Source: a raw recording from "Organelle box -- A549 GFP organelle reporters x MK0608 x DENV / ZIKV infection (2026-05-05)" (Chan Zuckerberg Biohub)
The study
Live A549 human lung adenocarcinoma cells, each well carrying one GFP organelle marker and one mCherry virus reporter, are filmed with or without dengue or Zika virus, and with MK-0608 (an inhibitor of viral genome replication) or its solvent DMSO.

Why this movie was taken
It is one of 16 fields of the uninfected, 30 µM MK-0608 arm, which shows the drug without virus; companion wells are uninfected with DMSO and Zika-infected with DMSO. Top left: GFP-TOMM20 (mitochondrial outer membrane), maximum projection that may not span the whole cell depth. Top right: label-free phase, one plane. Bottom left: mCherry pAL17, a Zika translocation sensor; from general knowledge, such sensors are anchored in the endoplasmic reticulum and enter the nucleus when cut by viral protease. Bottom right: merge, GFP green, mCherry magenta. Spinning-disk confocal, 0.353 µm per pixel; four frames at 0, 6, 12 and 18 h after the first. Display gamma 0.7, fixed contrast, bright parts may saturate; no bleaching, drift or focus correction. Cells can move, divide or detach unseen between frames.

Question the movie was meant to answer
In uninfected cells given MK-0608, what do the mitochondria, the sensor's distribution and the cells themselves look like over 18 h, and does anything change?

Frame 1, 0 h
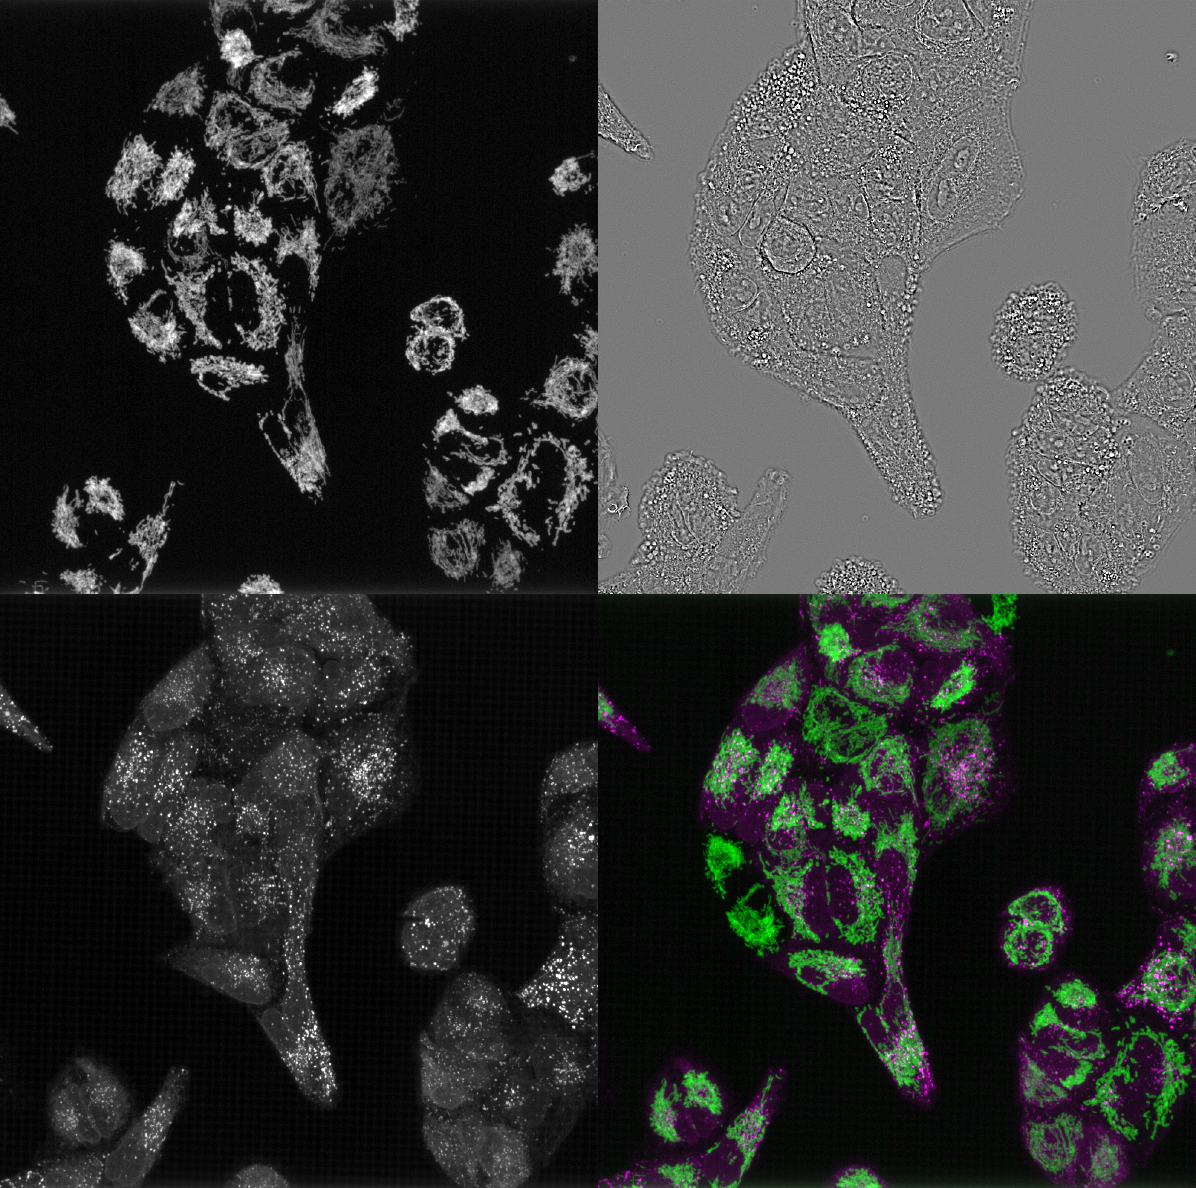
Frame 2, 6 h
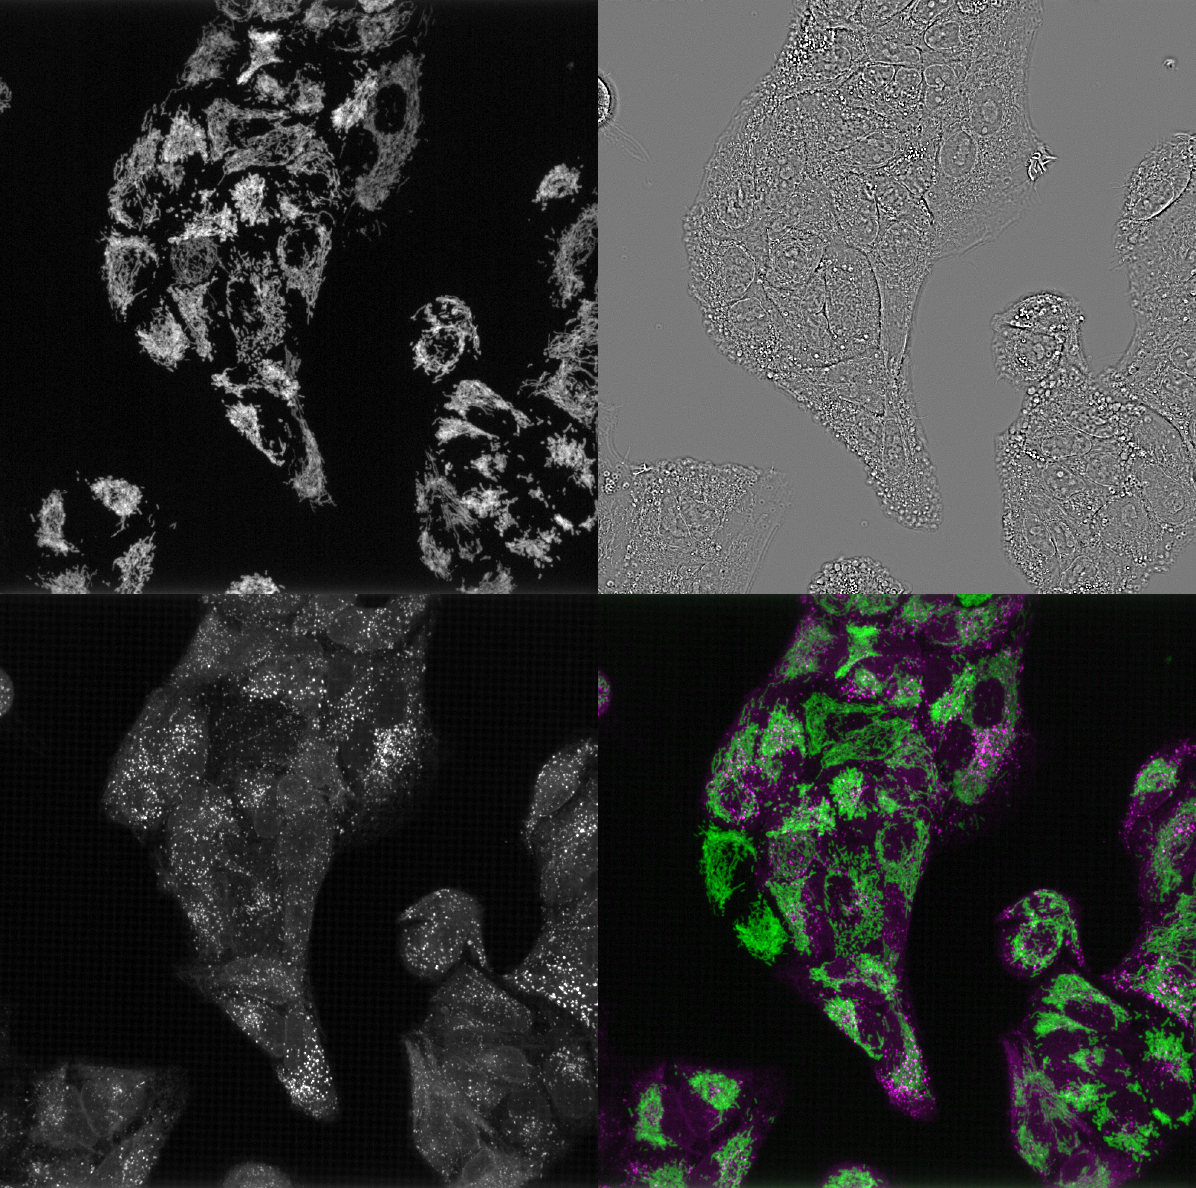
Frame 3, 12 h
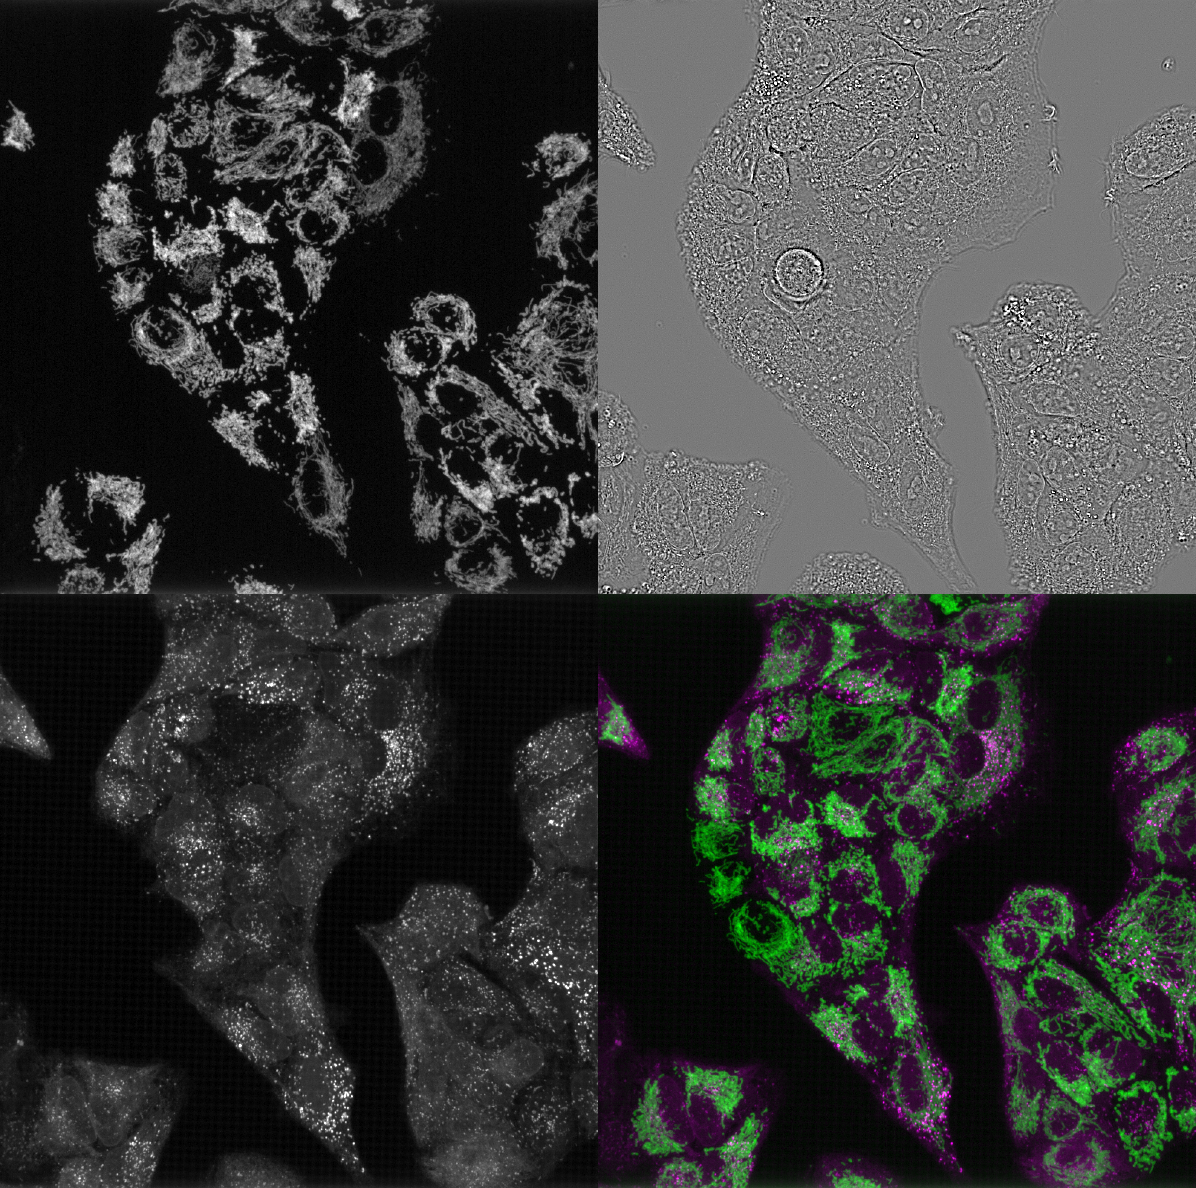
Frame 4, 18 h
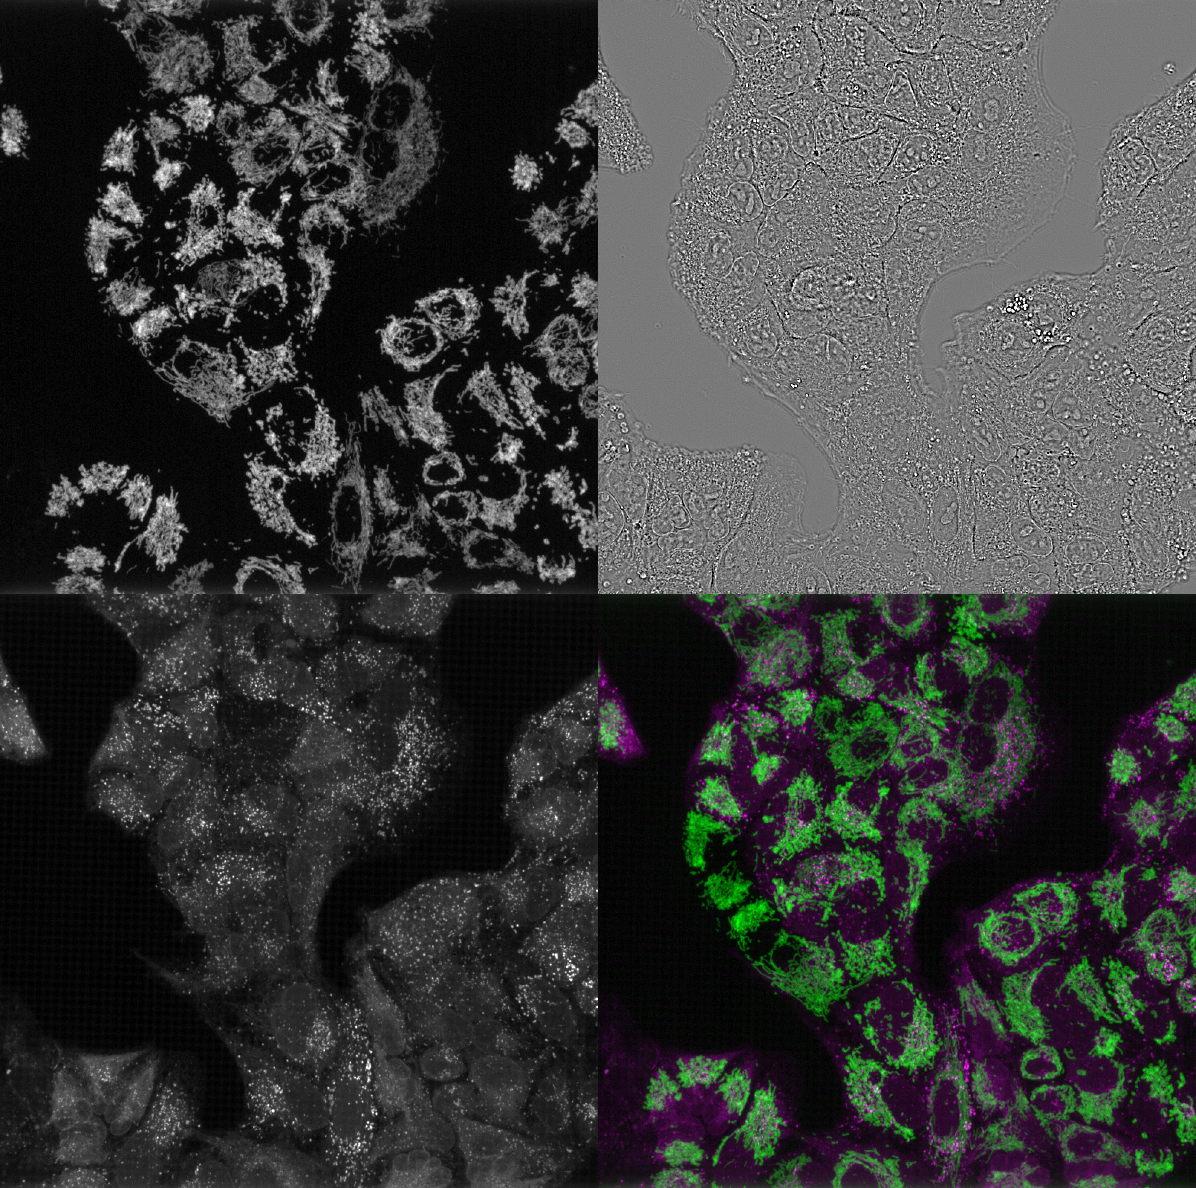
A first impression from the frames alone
One weakly TOMM20-labelled cell stays in place for 18 h and is round more than once, possibly an enclosed or perched cell. Seen: a dim TOMM20 patch occupies about the same site in all four frames. Phase shows a sharp round outline there at 0 h, no bright-rimmed sphere at 6 h, a bright sphere over a crescent-shaped edge at 12 h and a partly outlined oval at 18 h. TOMM20 is still threadlike at 18 h, which argues against a corpse. Established: mitotic cells round up once, briefly, while cells taken inside a neighbour (entosis) stay round and can press the host nucleus into a crescent. Inference: repeated rounding without a clear daughter pair fits a perched or enclosed living cell better than one mitosis. The weak TOMM20 could be low expression or a body lying outside the projected depth.

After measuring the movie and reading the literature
A dim cancer cell is round twice in 18 hours
In uninfected lung cancer cells given an antiviral drug, what appears to be one living cell with faint mitochondria stayed in nearly the same place for 18 hours and was clearly round in two of four pictures, but these pictures cannot show whether it sat among its neighbours, divided, or was inside one of them.

The pictures show one living-looking cell with faint mitochondria inside the main colony, in 4 of 4 frames and clearly round in 2 of 4. They do not show why it is round or whether it is inside another cell. The tests that would decide, a depth-resolved host membrane and a DNA marker at short intervals, cannot be run on these files.

Its mitochondria carry about 0.6 of the usual TOMM20 signal. A dim patch recurs by chance at a random site in 0-1.3% of draws, so one persistent cell is likely, though lasting dim patches occur elsewhere, 8 of 69 in six movies. The outline exceeds every null position at 0 and 12 h, is undetectable at 6 h, and at 18 h is only at the 99th percentile, below the strongest null. Because phase is a single plane, a focus change could contribute to the loss at 6 h. The threadlike mitochondria argue against a corpse. As the cell is dim even when not sharply round, low expression is likelier than rounding as the reason, but missing depth is not excluded.

At 0 h a nucleus-like body lies within the outline, which argues against mitosis then. At 12 h no nucleus is visible, and other mitosis-like spheres look similar, so a division near 12 h is possible. Against it, no second dim daughter is resolved nearby at 18 h.

Enclosure stays open. Bright mitochondria overlap the outline, but a projection could produce that from cells at different heights. The crescent under the sphere resembles a host nucleus in entosis, yet bright mitochondria lie in part of it. No vacuole or host membrane is resolved. My test for mitochondrial strands leaving the body, which found 2-4 in a flat control cell in every frame, found none at 12 and 18 h; this goes against a spread cell, although bright neighbours may hide strands. I put a perched, wedged or dividing cell at about 55% and an enclosed one at about 35%.

It is a single case: four other sharp rims in drug, DMSO and Zika wells were each sharp once. Nothing ties it to MK-0608. The record does not mention it. The nearest paper, PMC5624876, filmed round living inner cells in attached A431 and MCF7 cultures, some of which escaped; reviews describe long survival and division inside the host. What could be new is only an A549 example that rounds twice, and that is not established.

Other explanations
1. Living cell enclosed in a neighbour (cell-in-cell, entosis), about 35%. For: sharp round outline in 2 of 4 frames, bright mitochondria overlapping and around it, a crescent at 12 h, no strands leaving it at 12 or 18 h. PMC5624876 describes a crescent host nucleus and host mitochondria around the vacuole. Against: no vacuole or host membrane resolved, no closed outline at 6 h, bright mitochondria in part of the crescent, so it may be a cell margin. Not testable here.

2. One mitosis explains every frame, about 5%. Against: a nucleus-like body within the outline at 0 h. It can explain 12 h. Size evidence is weak: 16.6 µm against 17.3-20.8 µm for the four followed rims. At 18 h the nearest other dim patch is 29.6 µm away, but a daughter under bright mitochondria could be missed.

3. Different cells at the site in turn, about 5%. Against: chance recurrence of dim patches is 0-1.3%. That null uses random sites, so a neighbouring dim sister is not excluded.

Separate question, the dimness: rounding alone does not explain it, because it is 0.64 at 6 h and 0.62 at 18 h. Low expression is likelier; another cell at the right is similarly dim. A body partly outside the projected depth cannot be excluded.

Corpse: disfavoured by threadlike mitochondria; dead-looking spheres in the Zika well have blobby or diffuse TOMM20.

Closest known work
Nearest, PMC5624876 (opened, passages): entosis in attached A431 and MCF7 cells at 1.5-2%; round inner cell, crescent host nucleus, host mitochondria around the vacuole, inner mitochondria functional until stage III, exit in 4 of 13 filmed cells. Same: round living cell, surrounding mitochondria, possible crescent. Differs: other lines, enclosure shown by electron microscopy, hourly frames. Left as new: only a possible A549 example and the repeated rounding, which the passages read do not describe; neither is established here.

PMC5505699 (opened, passages): mitosis can drive entosis in attached epithelial cells. Differs: entry was shown there, not here.
PMC9102690 (opened, passages): review; inner cells can stay viable many hours, divide inside or escape (12-18% released).
PMC10907354 (opened, passages): review; inner cells may stay unchanged over 24 h; cell-in-cell structures in lung cancer.
PMC7563411 (opened, passages): review; entosis in lung adenocarcinoma; in an attached BxPc3 model most inner cells show no degeneration.
PMC4862633 (not opened, search result): the compound class against Zika.
No A549 live record of this sequence appeared in a limited search.

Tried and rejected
- Repeat search: single-frame round cells in several wells, 0 of 4 followed were round twice.
- Strand-crossing test for a spread rather than closed cell: works on a flat control cell, gives little or nothing here, and so goes against a spread cell at 12 and 18 h; ambiguous because bright neighbours hide dim strands.
- Stricter rim null: keeps 0 and 12 h, weakens 18 h, finds nothing at 6 h.
- Second dim daughter at 18 h: none within 29 µm, but partly hidden.
- Drift from a static speck: not reliable over 12-18 h.
- pAL17: does not by eye separate this cell from its neighbours.
- Drug effect: not supported; one cell, and rounding occurs in other arms.
- Artefacts: saturation negligible; no repeated frames by eye. Phase is one plane, so a focus change could hide or sharpen the outline; this was not excluded, and could contribute to the 6 h loss. The GFP projection can create overlap and may miss depth.

